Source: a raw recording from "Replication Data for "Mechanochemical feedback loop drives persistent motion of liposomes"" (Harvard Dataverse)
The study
The authors combine purified E. coli MinD and MinE with ATP and cell-sized liposomes on a negatively charged supported lipid bilayer. No cells are present. MinD is an ATPase that binds membranes with ATP; MinE stimulates its ATP hydrolysis and release. The collection varies buffer salts, lipid phase separation and the position of MinE's tag.

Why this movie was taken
It is one recording of the MinD + MinE-His condition, in buffer without MgCl2 (inferred). The paper's default is 2.5 µM MinD, 5 µM MinE and 2.5 mM Mg-ATP. Columns, left to right: mCherry-MinD (magenta), Atto488-MinE (green), Atto655-PE lipid (grey; in bilayer and liposomes). Rows, from one confocal z-stack per frame (0.6 µm steps): top, bilayer level seen from above (mean of 2-3 planes); middle, maximum projection of planes from about 2 µm higher; bottom, x-z side view, bilayer side down. 40 frames, 120 s apart, 0 to 78 min; 0.078 µm/pixel, so panels are about 20 µm wide. Frame 1 is 42 min into the recording; time of protein addition is unknown. The stack misses the liposome's top. Images are lightly smoothed; contrast is fixed per panel, and the brightest objects clip.

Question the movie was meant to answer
How are MinD and MinE distributed on the bilayer and liposome over time, and do the liposome's position or shape change?

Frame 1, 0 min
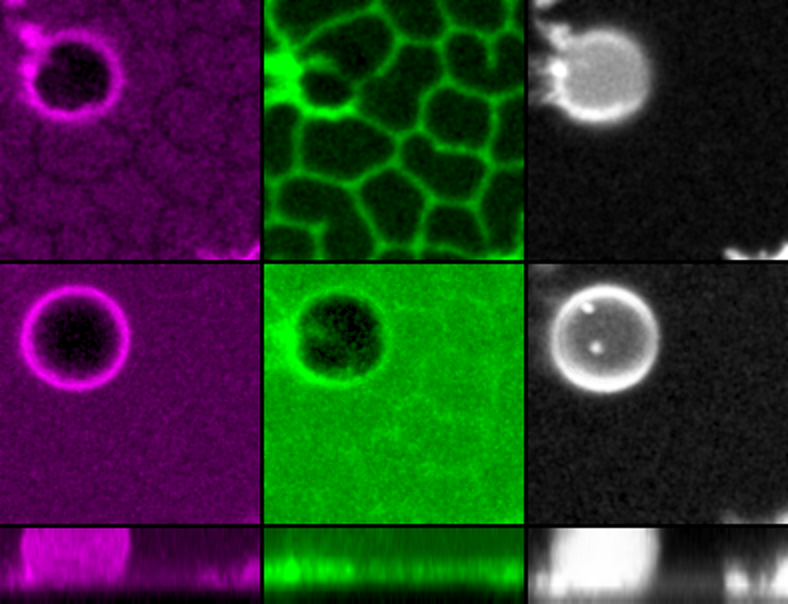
This is a cell-free version of the *E. coli* division-site machinery: MinD, MinE and ATP act on a flat bilayer with a liposome about 8 µm wide resting on it. In general, MinD-ATP binds anionic membrane cooperatively and recruits MinE. MinE stimulates MinD's ATPase, and MinD leaves the membrane, exchanges nucleotide in solution and rebinds. This cycle can organise both proteins into waves or standing patterns. Here both membranes draw on one protein pool, so the movie tests how they share it and whether the liposome moves or deforms.

The proteins have already patterned the bilayer, as expected 42 min into the recording. MinE forms a network of narrow lines around MinE-poor compartments, while MinD fills the compartments and is faintly depleted along similar lines. One frame cannot show whether this mesh is stationary.

MinD coats the liposome as a nearly even ring, whereas MinE is weak around most of it and concentrates near the base, beside lipid clumps that probably help hold it. Both proteins are scarce in the lumen, so the membrane appears sealed and is probably loaded from outside; a couple of lipid puncta inside are probably small enclosed vesicles. The liposome is round at its mid-level, but its base is slightly indented where a MinE line meets it. Because contrast is set per panel, brightness does not give the MinD:MinE ratio.

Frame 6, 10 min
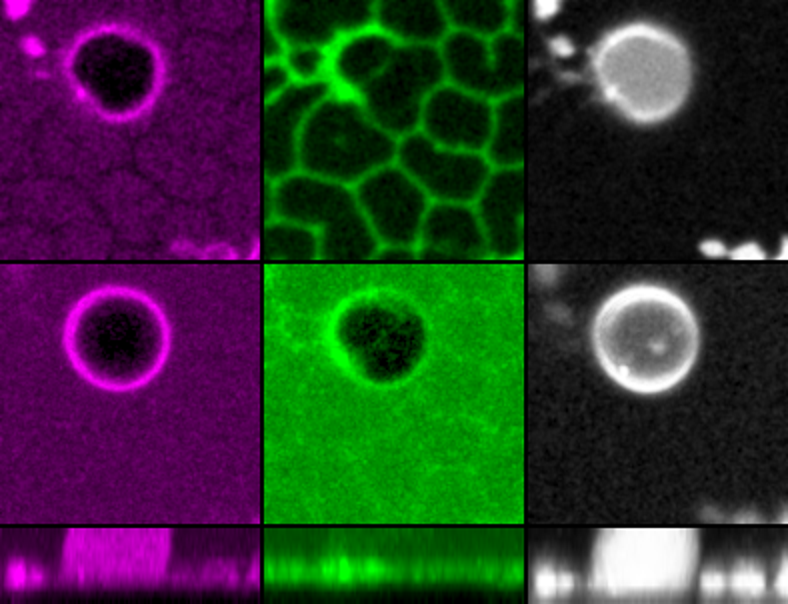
The liposome is migrating across the bilayer. It ends about 3.3 µm away after 10 min, along a curved path of about 3.8 µm at 0.3–0.45 µm/min; its heading swings by roughly 70° but always leads away from the lipid clumps. Stage drift is excluded because the distant MinE mesh stays in place, so that part of the pattern is close to stationary. Lipid at the opposite edge creeps the other way, which argues against uniform flow.

MinE stays polarised as the liposome moves: its strongest signal follows the trailing side of the base, and a weaker excess reaches up that flank. MinD remains nearly even at mid-level. The base becomes flattened and angular on the trailing side while the mid-level stays round, suggesting local deformation near the contact. Probably, ATP-driven MinD–MinE turnover keeps adhesion or membrane tension unequal front to back, though release from a stretched lipid link could also contribute.

The clumps are left behind, so they were not firm anchors as I suggested. MinE lines reorganise around the moving liposome, and a small compartment forms behind it.

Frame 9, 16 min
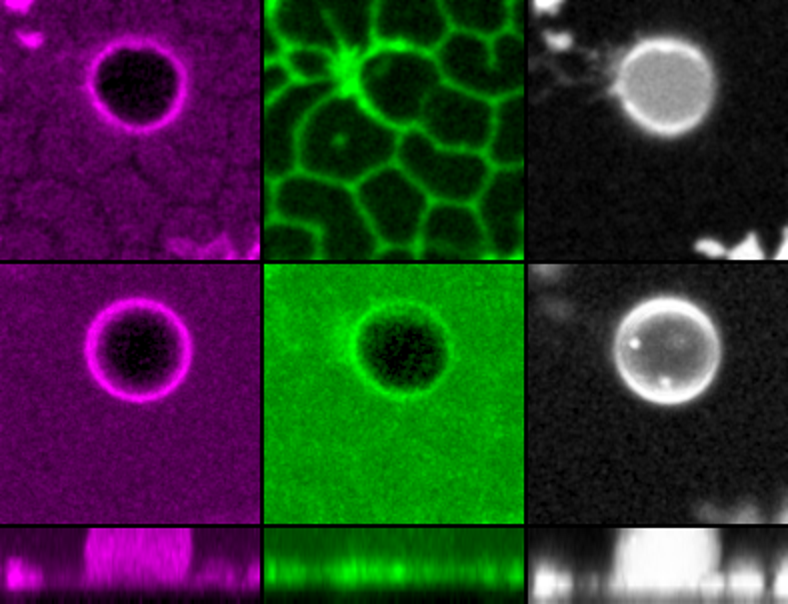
The liposome keeps migrating without pausing, about 1.9 µm in 6 min (easing from 0.37 to 0.25 µm/min) along its latest heading, while the distant MinE mesh stays put. Its continued travel well clear of the clumps makes release of a stretched link an unlikely motor; I favour protein-driven adhesion or tension differences, though this condition alone cannot prove it. Thin lipid strands in the gap behind the base lie along MinE lines of the bilayer. They are probably lipid left behind on the mesh, although nothing here measures whether any of them is under tension.

The broad MinE patch tightens into a star-shaped hub that advances much less than the liposome, ending just behind the contact where the strands meet it. A MinE line still hugs the trailing base, but the excess up the flank weakens. The base also becomes rounder, so its earlier deformation was at least partly reversible.

MinE lines remodel locally: the compartment ahead is partitioned off beneath the liposome, and a MinE spot strengthens inside a neighbouring compartment. MinD still coats the mid-level evenly.

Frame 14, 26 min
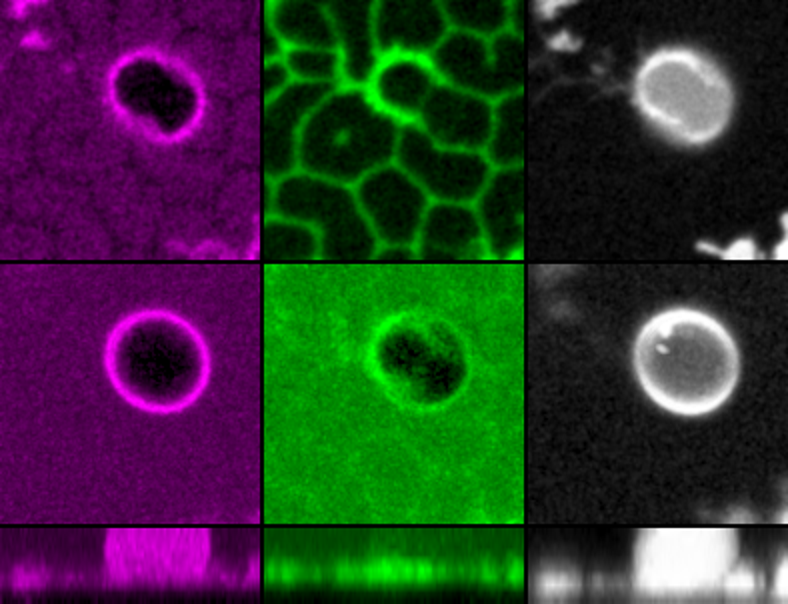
The liposome keeps migrating the same way but at about half its earlier speed, roughly 1.7 µm in 10 min (0.15–0.19 µm/min). Something therefore drives it less or resists it more; the lipid strands behind it still lie along MinE lines, so drag from stretched tethers is not shown.

Its base now deforms progressively. It flattens by 20 min, then develops opposing indentations, giving a two-lobed base, by 24 min about 1.3 times longer than wide and elongated roughly along the direction of travel in both the MinD and lipid signals. The mid-level follows only weakly, becoming about 9% longer than wide, so the strain is strongest near the contact: local bending or uneven adhesion, not division.

The MinE hub behind the contact largely dissolves, and its lines tighten into a thick ring beneath the trailing lobe. That compartment shrinks mainly because its rear wall advances in step with the liposome's rear edge while its front wall hardly moves. The indentations lie near this front wall, suggesting that the MinE pattern and base shape are coupled. MinE could locally alter adhesion or membrane tension, or the pattern could follow the shape; these frames cannot tell which leads. The distant mesh remains stationary.

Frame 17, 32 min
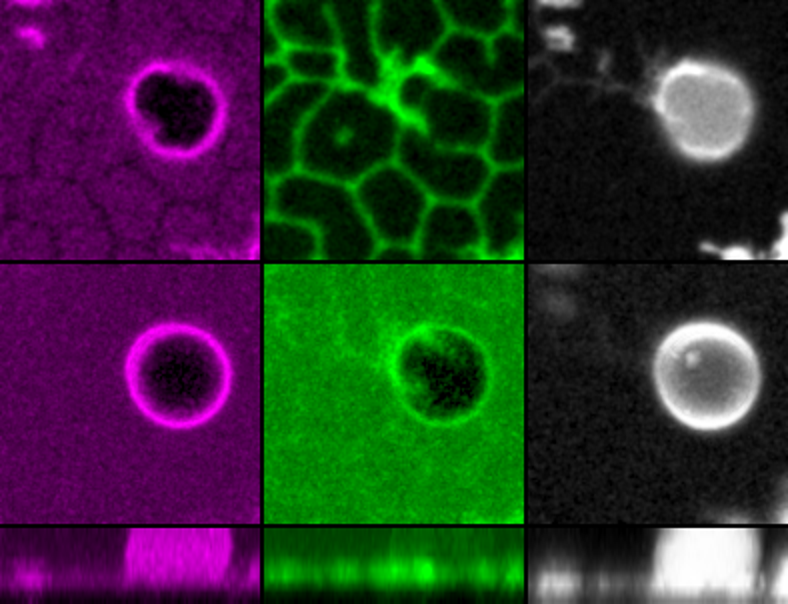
The liposome speeds up again, moving about 2 µm in 6 min in the same direction, close to its original 0.3 µm/min. The earlier slowdown was therefore not a lasting loss of drive. Several short lipid strands now fan from the trailing base, again along spikes of the MinE pattern, and their increase while the liposome accelerates argues against tether drag as the brake.

The base partly rounds up as its trailing lobe shrinks and its leading lobe takes over, and the slight mid-level ovality begins to relax with it. One flank still carries a notch in the MinD outline, near the end of a thick MinE line. This notch advances less than the liposome, as if the base were sliding past a feature of the bilayer pattern. That strengthens the link between MinE lines and base shape, without proving which leads.

The MinE ring breaks up into a spiky, thick rear patch around a smaller compartment, now under only the trailing part of the base. MinE thus stays rear-biased, while MinD remains even at mid-level and the distant mesh holds still.

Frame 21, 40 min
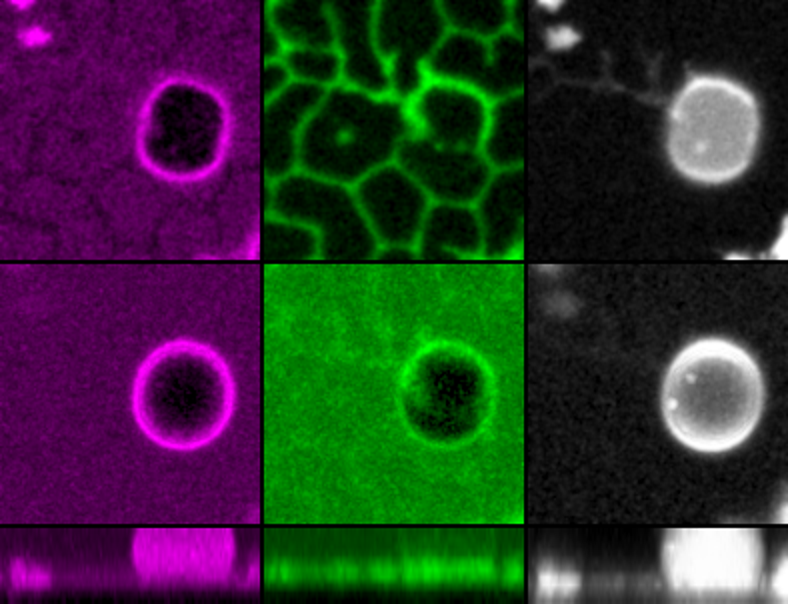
The liposome keeps migrating but slows and turns. It covers about 1.6 µm net in 8 min (0.33 falling to about 0.2 µm/min), and after the first few minutes its heading has swung by about 70° from its earlier diagonal path. Lipid strands already laid down behind it stay in place along MinE lines, and new segments appear as the liposome moves off; this looks more like lipid left behind and pinned on the mesh than taut tethers.

The turn accompanies a reorganisation of MinE beneath the base. The small rear compartment closes into a star-shaped hub by 34 to 36 min. MinE then extends from this hub along the walls of the next compartment, forming a thick arch around the back and both flanks of the base. An older mesh line stays in place as the base slides over it, and survives beneath the leading half only as a thin, broken row of spots.

The notch fades and both base and mid-level become almost circular at 34 to 36 min, so the earlier strain relaxes. The base then narrows between the arch's arms and elongates along the new heading, and the mid-level becomes slightly oval too (about 9%). This fits MinE-rich zones weakening adhesion or altering tension, with the open front probably setting the heading, though the reverse causality remains possible.

MinD stays even at mid-level, and the distant mesh is still stationary.

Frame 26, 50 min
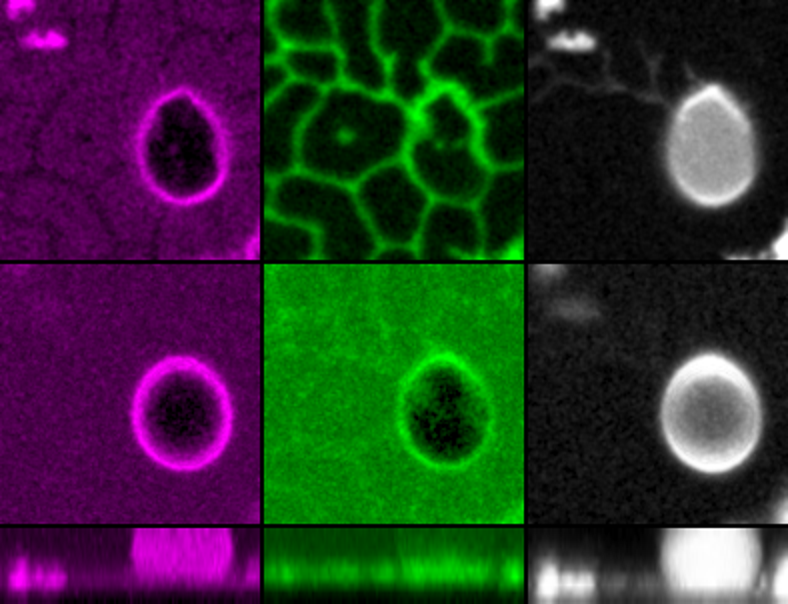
The liposome keeps to its new heading but slows to about 0.14 µm/min while stretching along its path. Its front advances about 1.9 µm, its rear only 0.9 µm. The base starts to narrow by about 44 min, tapers by 46 and ends as a teardrop with a pointed tail, roughly 1.3 times longer than wide. The mid-level becomes more oval too (about 17%), so the strain is spreading up the liposome.

The MinE arch sharpens around this tail, and the broken line beneath the base opens into stubs, joining the rear compartment to the one ahead. The base outline now largely follows that joined enclosure. MinE probably squeezes or weakens adhesion at the rear while the front spreads into MinE-poor membrane, though the pattern could instead be following the shape.

The lipid strands barely move and still overlie MinE lines, as expected for lipid pinned along the mesh. MinD stays nearly even at mid-level; at the base its rim is now somewhat stronger toward the front, away from the MinE arch.

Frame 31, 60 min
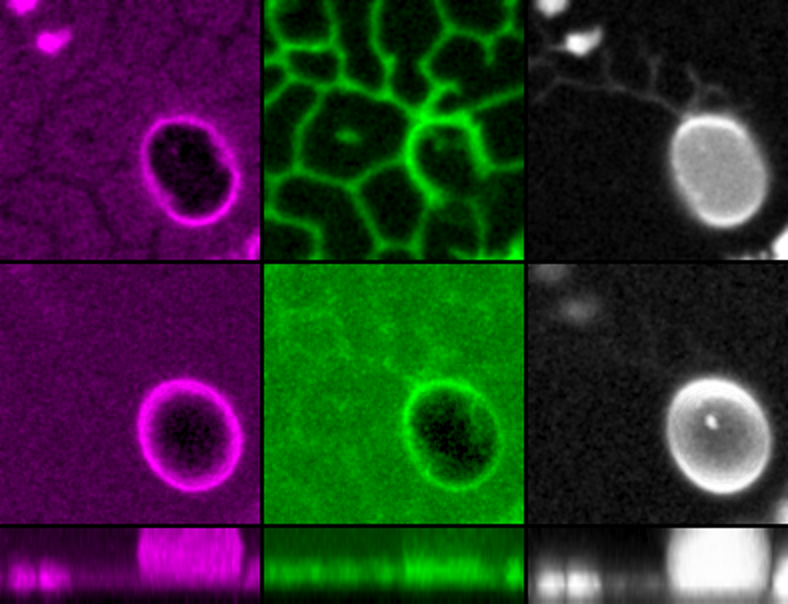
The liposome retracts its tail and moves slightly faster again. It covers about 1.7 µm in 10 min (near 0.17 µm/min), and this time the rear advances farther (about 2.1 µm) than the front (1.6 µm). The MinD-coated rear starts to pull in at once and retracts fastest up to 54 min, while the front creeps steadily. Stored strain from the earlier stretching was probably released as rear adhesion gave way.

The retraction leaves lipid behind: at 52 min a nub of lipid stays at the old tail tip, still linked to the base, and by 54 to 56 min it lies on the bilayer as a faint strand along MinE lines. MinE regathers into a hub there, with a thick arch beneath the rear and one flank; its line under the front fades.

The base becomes a tilted oval, and the mid-level stays similarly oval but tilts too. By 58 to 60 min MinD bends inward on both flanks, near the ends of the MinE arms, again linking pattern to shape. MinD stays even at mid-level, but along the base its rim is weaker where MinE is strong and stronger at the front.

The lipid puncta in the lumen keep shifting from frame to frame without obvious MinD or MinE, so they are probably small enclosed vesicles. The distant mesh stays put.

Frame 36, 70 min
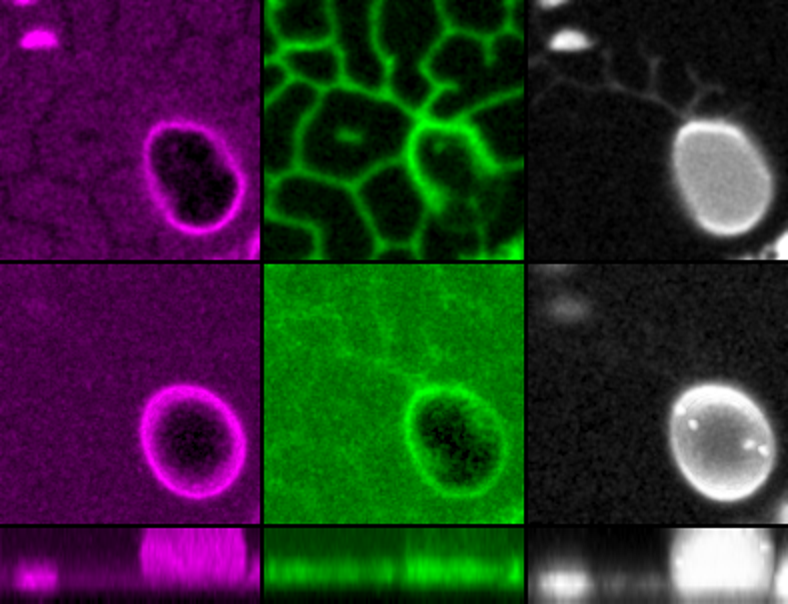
The liposome almost stalls: its centre creeps about 0.6 µm in 10 min (near 0.06 µm/min, a third of the previous rate) along the same heading, most of it in the first 4 min. The front gains about 0.7 µm and the rear only 0.3–0.5 µm, so base and mid-level lengthen slightly again. With no rear release here, this hints at a repeat of the earlier stretching phase, though the difference is small.

MinE consolidates rather than rearranging. The arch thickens around the rear and both flanks, while the line across the front fades further, leaving a horseshoe open toward the heading. The MinE rim on the mid-level also stands out more continuously from the solution, partly because the solution signal is falling. The base fits into the horseshoe: the rear blunts and the flanks straighten between the arms, with MinD still bent inward on both. Asymmetric MinE thus persists during near-arrest, so it does not by itself set speed; rear adhesion or resistance ahead may now be limiting.

MinD stays nearly even at mid-level, but along the base it remains strongest at the open front and weaker beside the MinE arch. The lipid strands remain fixed along MinE lines. The lipid puncta fluctuate in number and position, consistent with vesicles drifting through the imaged planes rather than accumulating.

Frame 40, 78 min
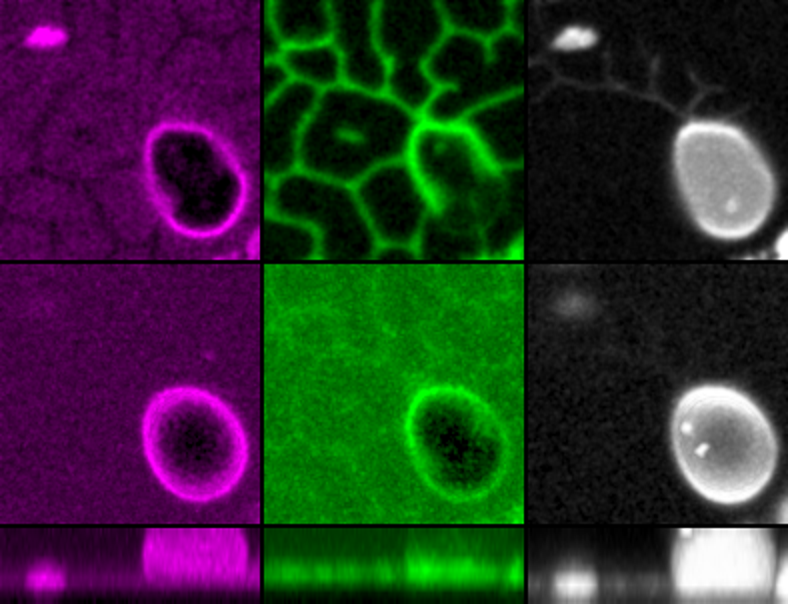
The liposome is now almost arrested. It creeps only about 0.2 µm along its heading in 8 min (roughly 0.03 µm/min). Its front still gains slightly more than its rear (about 0.3 against 0.1 µm), so base and mid-level lengthen by only 1–2%. The stretching I suspected at 70 min thus continues only marginally, and the oval shape persists without rear release.

The MinE horseshoe still grips the rear and both flanks, while the line beneath the front has nearly dispersed into haze. MinE asymmetry thus survives without appreciable transport, perhaps because the base has settled into the MinE-poor opening, or because a neighbouring lipid body lying close ahead resists it. A small MinD-coated lipid clump behind creeps about 0.5 µm, so objects on the bilayer are not generally immobilised.

MinD still intrudes inward on one flank of the base near the tip of a MinE arm, and less sharply on the other flank. These bends have hardly changed since about 60 min, so they are standing features of the arrested base rather than new deformation. MinD stays nearly even at mid-level but is stronger at the front of the base than beside the MinE horseshoe. A lipid punctum appears at base level without matching MinD, supporting vesicles inside the sealed lumen.

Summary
MinD-ATP binds both membranes and MinE drives its release. This known cycle maintains a largely stationary bilayer mesh: MinE lines surround MinD-filled compartments. MinD coats the liposome nearly evenly at mid-level, whereas MinE concentrates beneath its rear.

The liposome leaves its lipid clumps and travels about 12 µm net. It moves at 0.25–0.45 µm/min until 16 min, its heading swinging by about 70° in the first 10 min. It slows to about 0.17 µm/min with a two-lobed base by 26 min, speeds up until 32 min, then rounds up and turns by 40 min as MinE arches around its rear. It stretches into a teardrop by 50 min, retracts its tail between 50 and 56 min, and nearly stops by 70–78 min, still oval and held in a MinE horseshoe open ahead.

Rear MinE probably weakens adhesion or alters membrane tension, but the pattern could instead follow the liposome. That Min cycling can do mechanical work on adhering membrane is known from flat vesicles, which spread on supported bilayers during Min oscillations [PMC7986748].

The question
The movie answers the descriptive question clearly. MinE forms lines on the bilayer and is rear-biased at the liposome base (0, 16, 40, 60, 78 min). MinD fills the compartments and rings the liposome almost evenly at mid-level, although this ring partly clips after about 15 min, which could hide small differences. At the base its rim becomes stronger in front than beside MinE by 60–78 min. Position changes clearly between 0 and 60 min, against a fixed distant mesh. Shape changes too: the base is lobed at 26 min, tapered at 50 min and oval at 60–78 min. The mid-level is round at 16 min, slightly oval at 26–28 min, round again at 34–36 min and oval from 40 min on.

It answers the mechanism only partly. There is one liposome, no control without ATP or MinE, and no view of its top. MinE asymmetry also persists during near-arrest.

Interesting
1. Lipid strands lie on MinE lines behind the liposome from 6 min onward and stay fixed from 40 to 78 min. At 50–56 min the retracting tail leaves a lipid nub that becomes such a strand. Lipid may be shed where MinE-rich lines meet the base, or shed lipid may pin those lines. The match is clear; causality is not. Test: label liposome and bilayer lipids differently, then remove ATP.

2. The MinE rim at liposome mid-level is patchy at 0 min but more continuous by 40–78 min, as the liposome becomes oval. MinE recruitment may help deform the membrane, or the rim may reflect changed geometry in the projection. The MinE signal in solution also falls through the movie, which raises the rim's contrast, so I am only moderately sure of the gain. Test: image full-height stacks with calibrated MinE:MinD ratios, and titrate MinE.

3. A MinE spot appears inside one compartment by 10–12 min and becomes a short bar by 60–78 min, without dividing it. It could be a stalled partition or a membrane defect. I am sure it persists, unsure why. Test: photobleach it to measure turnover, and compare lipid mobility there.

